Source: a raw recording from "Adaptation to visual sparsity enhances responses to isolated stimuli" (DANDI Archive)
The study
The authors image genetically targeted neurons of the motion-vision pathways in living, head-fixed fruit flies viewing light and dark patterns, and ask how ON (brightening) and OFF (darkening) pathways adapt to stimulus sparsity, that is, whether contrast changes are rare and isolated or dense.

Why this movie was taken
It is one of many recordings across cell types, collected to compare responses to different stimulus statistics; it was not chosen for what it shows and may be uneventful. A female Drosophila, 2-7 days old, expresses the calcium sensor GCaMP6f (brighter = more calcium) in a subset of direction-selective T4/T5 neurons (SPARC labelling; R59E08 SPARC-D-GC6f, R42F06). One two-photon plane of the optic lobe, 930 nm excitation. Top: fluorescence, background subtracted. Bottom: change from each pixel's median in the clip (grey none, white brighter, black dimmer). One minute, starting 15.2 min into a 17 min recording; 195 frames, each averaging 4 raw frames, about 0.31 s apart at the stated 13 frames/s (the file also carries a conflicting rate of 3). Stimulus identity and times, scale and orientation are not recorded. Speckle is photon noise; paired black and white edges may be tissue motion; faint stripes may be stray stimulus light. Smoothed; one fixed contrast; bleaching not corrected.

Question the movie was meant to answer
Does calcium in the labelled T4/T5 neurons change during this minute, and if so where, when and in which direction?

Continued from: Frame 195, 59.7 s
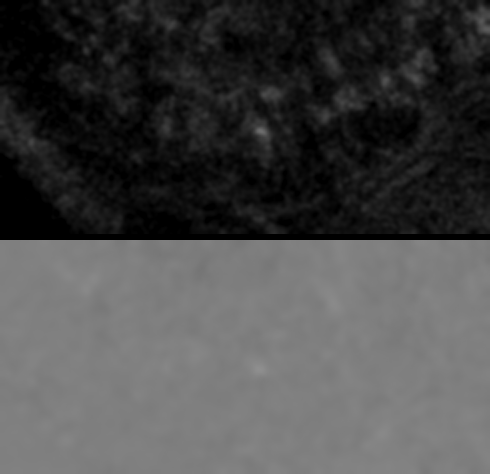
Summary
T4 and T5 neurons are known to compare brightness signals from neighbouring points in space, T4 for ON and T5 for OFF edges, and to carry motion direction into the lobula plate. GCaMP6f reports the calcium that enters when they are excited. Here the labelled neurons start near baseline, then respond in brief, local bursts. Activity crosses the neuropil inward from the marginal side three times, at 2.2–5.5, 15.7–17.5 and 28.0–29.8 s, one group handing over to the next as a moving edge crossing retinotopic columns would produce. It runs the other way, toward the margin, at 39.1–40.9 s and, more strongly, at 51.7–53.2 s. Between these, many groups rise together at 8.9–9.2 s, a deep arbor responds at 20.6–24.6 s, and a far-edge cluster leads its neighbours near 10 and again at 32 s. Clumps beside the pocket respond in turn at 13.5–17.2 s, and the later part of that series repeats at 38.8–39.4 s. After quiet from 44.3 to 50.8 s and the burst at 52 s, a last response at 57.8 s ends near baseline. The tissue slides by most of a fibre's width near 10–12.5 and 53–55.5 s, and by less at 18–25 s.

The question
Partly answered. Calcium very probably rises, transiently and locally, then returns to baseline; I saw no clear fall below it and no lasting change between 0.0 and 59.7 s. The best evidence is the ordered sweeps, above all at 28.0–29.8 s, when neighbouring arbors brighten and fade in turn while the dark pocket and resting clumps move by no more than about a third of a fibre's width. The 15.7–17.5 s sweep relights arbors of nearly the same shape as the first. Thin fibres that appear or vanish, as at 18–20 s, are weaker evidence, because the tissue was moving. The marginal band brightens up to threefold near 17 and 40 s without matching tissue movement, so it probably holds labelled cell bodies, which for T4 and T5 lie in the lobula plate cortex (PMC6797552); a small depth change remains possible. Nothing here identifies the stimulus, separates T4 from T5, or tests adaptation to sparsity.

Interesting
1. Three sweeps run inward and two run toward the margin. The first takes about 3.3 s, the others 1.5–1.8 s over similar or shorter paths. Opposite motion directions, at more than one speed, may drive intermingled, oppositely tuned cells. I am fairly sure of the orders and unsure of the cause. Aligning repeated edges of known direction and speed with single-cell traces would test it.

2. The paired beads, the clump above them, the winding process and the marginal band light up in similar combinations near 16.6 and 39 s, with a partial repeat at 57.8 s. The same cells may be driven again, their cell bodies included, or the fly may shift its brain in depth. The resemblance is secure, the cause is not. A calcium-insensitive red marker, volumetric imaging and behaviour video would separate these.

3. The ring of beads stays bright for about a second from 29.8 s, outlasting the groups before it. Its input may last longer, or these cells may clear calcium more slowly. Confidence is low from one event. Presenting identical edges at each column's receptive field and comparing decay times would distinguish them.

